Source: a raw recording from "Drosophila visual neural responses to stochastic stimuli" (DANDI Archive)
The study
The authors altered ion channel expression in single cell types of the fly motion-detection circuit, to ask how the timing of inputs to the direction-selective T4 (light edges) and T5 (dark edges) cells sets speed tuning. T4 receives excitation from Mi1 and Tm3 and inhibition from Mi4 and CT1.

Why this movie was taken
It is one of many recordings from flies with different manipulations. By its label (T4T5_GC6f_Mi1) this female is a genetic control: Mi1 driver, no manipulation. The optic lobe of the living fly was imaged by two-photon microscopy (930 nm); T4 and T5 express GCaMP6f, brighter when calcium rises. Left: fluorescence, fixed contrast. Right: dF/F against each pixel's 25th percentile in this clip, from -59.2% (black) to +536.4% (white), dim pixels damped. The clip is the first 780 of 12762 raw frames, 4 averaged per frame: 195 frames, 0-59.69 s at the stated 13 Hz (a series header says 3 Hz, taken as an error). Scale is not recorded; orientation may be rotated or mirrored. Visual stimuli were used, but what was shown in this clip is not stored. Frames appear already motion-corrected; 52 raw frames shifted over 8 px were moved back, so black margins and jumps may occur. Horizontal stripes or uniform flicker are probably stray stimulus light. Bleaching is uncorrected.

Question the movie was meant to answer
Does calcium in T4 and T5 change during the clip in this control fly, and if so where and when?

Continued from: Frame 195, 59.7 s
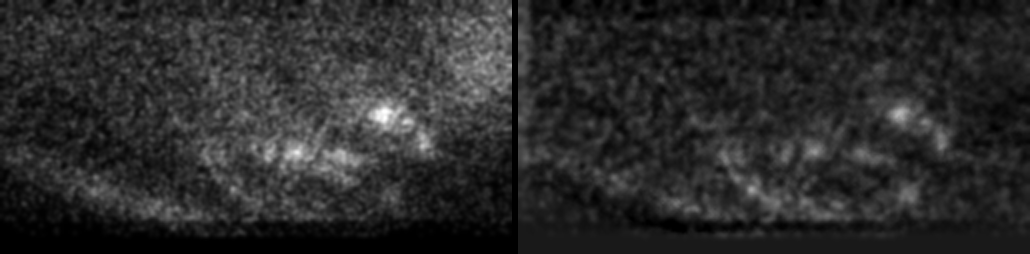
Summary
T4 and T5 compare inputs from neighbouring points in the eye and send direction signals to the four lobula plate layers. When they depolarize, calcium enters and GCaMP6f brightens. Here they rested for most of the clip and responded in short episodes at about 12-13.8, 23.7-24.6, 33.5-35.7 and 46.8-48.0 s, with another beginning at 59.4 s. Other flies, recorded from the same starting point, brighten at these times too, so the episodes are very probably visual. The background light, outside the tissue as well, was high from about 12.6 to 22 s and from 36 to 45 s, so the screen probably brightened near 12 and 34 s and darkened near 24 and 47 s. Within the neuropil the active patches travelled from margin to interior near 12 and 24 s and from interior to margin at 34-35 s, as retinotopic cells should when edges cross the eye in opposite directions. The outer band rose most near 12 and 34 s. It also rose without the neuropil at 15.1-15.7 and 17-18.5 s. Weaker local rises came at 8.3-9.8, 32.3-33.2, 40.9, 43.1 and 57.8 s. Brain movement accompanied several episodes and distorted their shapes, most of all at 11-12.3 s.

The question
Yes, with good confidence: calcium in T4/T5 neurites changes in this control fly. The strongest evidence is shared timing. The episodes coincide with those of other flies, including another control of this genotype in which the active zone follows the same path. Movement through focus cannot readily explain a schedule shared between animals, although it contributes to the size and outline of individual patches. The neuropil responds at its margin, in its interior and in a patch toward the bright end, each rising about two- to threefold; the outer band rises at least fourfold. Rises not shared between flies, such as 15.4, 40.9 and 57.8 s, are less certain. The stimulus itself is not stored. Edge polarity and the reversal of direction are inferences from the light level and the travel of activity, and no lobula plate layer can be named, so direction and speed tuning cannot be measured from this clip.

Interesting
First, the outer band responds strongly when the light increases, but weakly near 24 s and hardly at all near 47 s, when it decreases. Another control fly shows the same preference. The band may be the innermost medulla layer, where T4 dendrites lie (PMC6361130), with the dark-edge responses carried by T5. Confidence is moderate. Labelling T4 alone, or aligning the stimulus record, would test it.

Second, the band rises alone at 15.4 and 17-18.5 s with nearly constant width, while the neuropil terminals stay quiet. Dendritic calcium may rise locally without reaching these terminals, or the active columns' terminals may lie outside the plane. Confidence is low. Imaging both compartments in one volume would decide.

Third, the brain moves in episodes and returns to similar views, and a large displacement comes at 11-12.3 s, just as the stimulus response starts. The fly may move in reaction to the screen; proboscis or gut muscles might also cause it. That the brain moves is nearly certain; the cause is a guess. Filming the fly during imaging would test it.

